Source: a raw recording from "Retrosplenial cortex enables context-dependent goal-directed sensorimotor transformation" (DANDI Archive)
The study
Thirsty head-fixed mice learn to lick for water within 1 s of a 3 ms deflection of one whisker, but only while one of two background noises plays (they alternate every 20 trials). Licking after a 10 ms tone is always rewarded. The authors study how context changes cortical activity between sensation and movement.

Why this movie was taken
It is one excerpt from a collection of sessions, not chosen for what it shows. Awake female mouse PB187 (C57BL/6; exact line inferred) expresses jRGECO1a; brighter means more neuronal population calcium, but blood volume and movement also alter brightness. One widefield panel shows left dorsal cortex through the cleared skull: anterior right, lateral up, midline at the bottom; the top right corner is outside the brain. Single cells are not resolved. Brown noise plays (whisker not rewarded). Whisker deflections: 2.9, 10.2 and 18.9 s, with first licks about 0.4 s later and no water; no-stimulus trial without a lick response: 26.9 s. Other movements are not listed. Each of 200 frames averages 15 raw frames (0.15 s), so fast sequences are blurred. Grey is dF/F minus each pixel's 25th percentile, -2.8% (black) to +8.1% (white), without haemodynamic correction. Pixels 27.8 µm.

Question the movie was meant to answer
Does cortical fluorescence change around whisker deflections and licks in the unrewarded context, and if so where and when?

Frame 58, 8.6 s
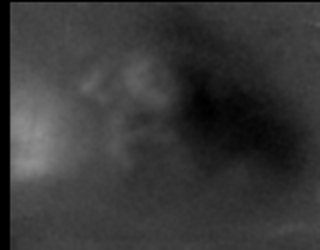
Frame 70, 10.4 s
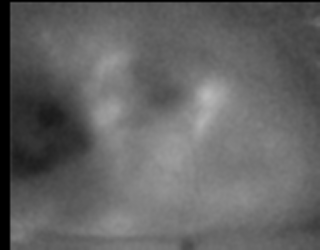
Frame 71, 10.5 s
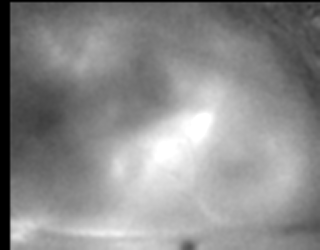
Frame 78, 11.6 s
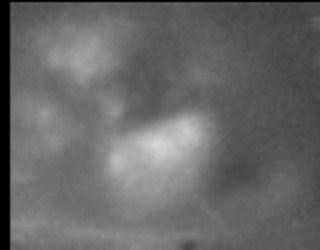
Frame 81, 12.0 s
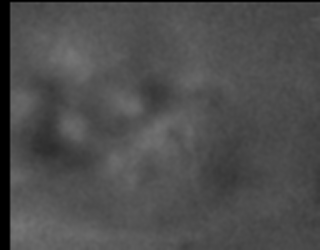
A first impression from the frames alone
Lows start in the tongue-jaw/frontal band and reach the barrel field about 0.7 to 1.6 s later, possibly as a slow front-to-back wave of silence. The notes treat the oblique frontal low and the barrel lows as separate recurring events, but they occur in a consistent order. The frontal/tongue-jaw band is low at 8.6 s and the barrel field at 9.3-9.4 s. The other pairs are 16.2-16.4 s then 18.0-18.2 s, 22.4 s then 23.1 s, and 28.9 s then 29.9 s. In the first pair retrosplenial (9.8 s) and visual (10.1-10.4 s) lows follow, as if silence moved backward. In at least two pairs the barrel field bursts in between (17.0 and 29.3-29.4 s). Visual cortex is raised during the frontal low at 8.6, 22.4 and 28.9 s. Slow oscillations and travelling waves are known in quiet cortex. A frontal low that predicts a barrel burst and then a barrel low, at second-scale lag, is not described in the background. The order is seen; the propagation and the neuronal silence are inferred. Four pairs with variable lag could still arise by chance.

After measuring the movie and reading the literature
One backward-moving cortical dim patch, not a rule
In this awake mouse a dim patch of calcium signal appeared to move once from frontal to barrel, retrosplenial and visual cortex in about 1.5 seconds, but only one of the four proposed frontal-then-barrel pairs shows this clearly, and across the clip dim barrel moments were no commoner after dim frontal moments than expected by chance.

The proposed rule, that frontal lows lead barrel lows, failed its main test: barrel minima were no commoner 0.6-1.65 s after frontal minima than at shifted times (0.42 against 0.50, p=0.74), and were commoner before them (0.58). One thirty-second clip has few events, so a weak effect could be missed. The decisive tests (full-rate session, haemodynamic correction, video, electrical recording) could not be run.

What is seen is a set of real, area-shaped dips. They appear within one 0.15 s frame, and local frame-to-frame changes far exceed those in one calcium-insensitive movie outside its global excursion. Reduced neuronal calcium is the likeliest cause. Silence is untested.

One of four pairs is as described. From 8.55 s a dark frontal band spreads medially, then laterally; the barrel field is dark at 9.3-9.6 s, retrosplenial cortex at 9.9 s and visual cortex at 10.2 s (R2 0.70). Even here the barrel border was dim at 8.25 s. In two other pairs the first low precedes, but frontal and barrel cortex are then dark together at 23.1 and 29.7-29.85 s. The remaining pair has the right order but a longer lag with intervening events. Barrel lows also occur alone, and two windows run forward from posterior cortex.

Other recordings are mixed. Frontal and barrel minima mostly coincide in PB188 and PB175 (0.86 and 0.80). PB175 has one similar sequence, and its threshold-defined barrel lows follow frontal lows above chance (0.65 against 0.30), although they coincide even more often (0.70). Template matching gave no consistent direction.

A relation noticed afterwards fits this movie better: all four frontal lows have a barrel burst within 0.45 s (p=0.005). It held in 1/7, 2/3 and 0/1 elsewhere.

Processing matters. Averaging 15 raw frames could turn two standing lows into apparent motion or hide fast order. The per-pixel 25th-percentile baseline shifts levels between areas, and so threshold-based onsets. The floor clips the deepest lows, and the excerpt cuts off the last event. None would produce local one-frame dips.

The source paper reports evoked maps and zero-lag pre-stimulus correlations, not these lows. The nearest opened paper, PMC5648115, describes delta-band propagation from frontal to visuoparietal cortex under anaesthesia, altered in waking; slow waves and local deactivation in waking are also known. What remains is one awake example of a known kind.

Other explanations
Probabilities overlap; 2 and 3 can coexist with the best explanation.
1. Frontal lows lead barrel lows as a rule, a backward wave: about 6%. For: episode 1; PB175 excess. Against: 1 of 4 pairs clear, p=0.74.
2. One genuine travelling low: about 35%. For: R2 0.70, similar PB175 sequence. Against: one event; the x70 to x52 jump between 0.15 s frames could be two standing lows; its slope was not tested against random windows, and a window in the opposite direction has R2 0.77.
3. Frontal low paired with a barrel burst and then a post-burst low: about 20%. For: bursts at 4/4 frontal lows. Around bursts, visual cortex is above null at 0-0.15 s and below at +0.9 s. Against: 1/7 PB175, 2/3 PB188 (p=0.095), 0/1 PB187's other session; barrel dip at +0.6 s (-1.05) is not outside null.
4. Blood volume or brain motion as the main cause: about 7%. For: uncorrected data; tdTomato had a large slow global excursion. Against: fast, local steps, but n=1 control movie.
5. Unlisted whisker or face movements drive the bursts and lows: untested.
6. Processing: see full report; it could create apparent motion or order but not the fast local lows.

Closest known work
Nearest: PMC5648115 (opened, keyword passages), widefield GCaMP6 in mice. Same: delta-band activity propagating from frontal somatomotor to visuoparietal regions, with anterior-posterior anticorrelation. Differs: under anaesthesia, altered when awake; haemodynamics corrected. Left as new: one awake example seen as a dip, passing barrel and retrosplenial cortex.
PMC10015011 (opened, keyword passages): voltage imaging; non-rhythmic 1-4 Hz waves in awake mice too, with broader directions and more local patterns. Differs: no frontal-to-barrel low in passages read.
PMC6331430 (opened, keyword passages): review; slow membrane-potential fluctuations in quiet barrel cortex and local activation or deactivation across areas, citing Fernandez et al. 2017. Differs: no second-scale order in passages read.
PMC13313688 (opened): zero-lag correlations only.
PMC9722264 and PMC8385384 (not opened; abstracts).

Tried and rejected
Could not be run: full-rate session, haemodynamic correction, pupil/whisker video, electrical recording. Not run: slope of episode 1 against random windows; viewing PB188 at 21.6 s.
Came out against or null: fixed-lag frontal to barrel (p=0.74), retrosplenial (p=0.22), visual (p=0.85), and lagged correlations; scan median p 0.30; slopes of pairs 2-4; visual rise (p=0.35).
Template search, mixed: episode 1 forward against time-reversed maximum r: PB188 0.65/0.47 (at 21.6 s), PB175 0.58/0.65, PB187's other session 0.46/0.43, tdTomato 0.47/0.43, rest of this movie 0.42/0.53. PB175's sequence matches this movie forward 0.60 (8.4 s), reversed 0.49. So forward is better in some and not others, the control differs little from calcium movies, and no p-value was obtained. My first draft wrongly said forward never beat reversed.
Went for the reader: PB175 barrel-after-frontal excess (0.65 against 0.30, median p 0.00), PB188 lean, and PB187's other session median p 0.00 from a median of one event, where before (0.71) exceeded after (0.49).
Laser movie: no frontal low below -1%; barrel lows at 6.0-7.1 s fall in a laser trial.

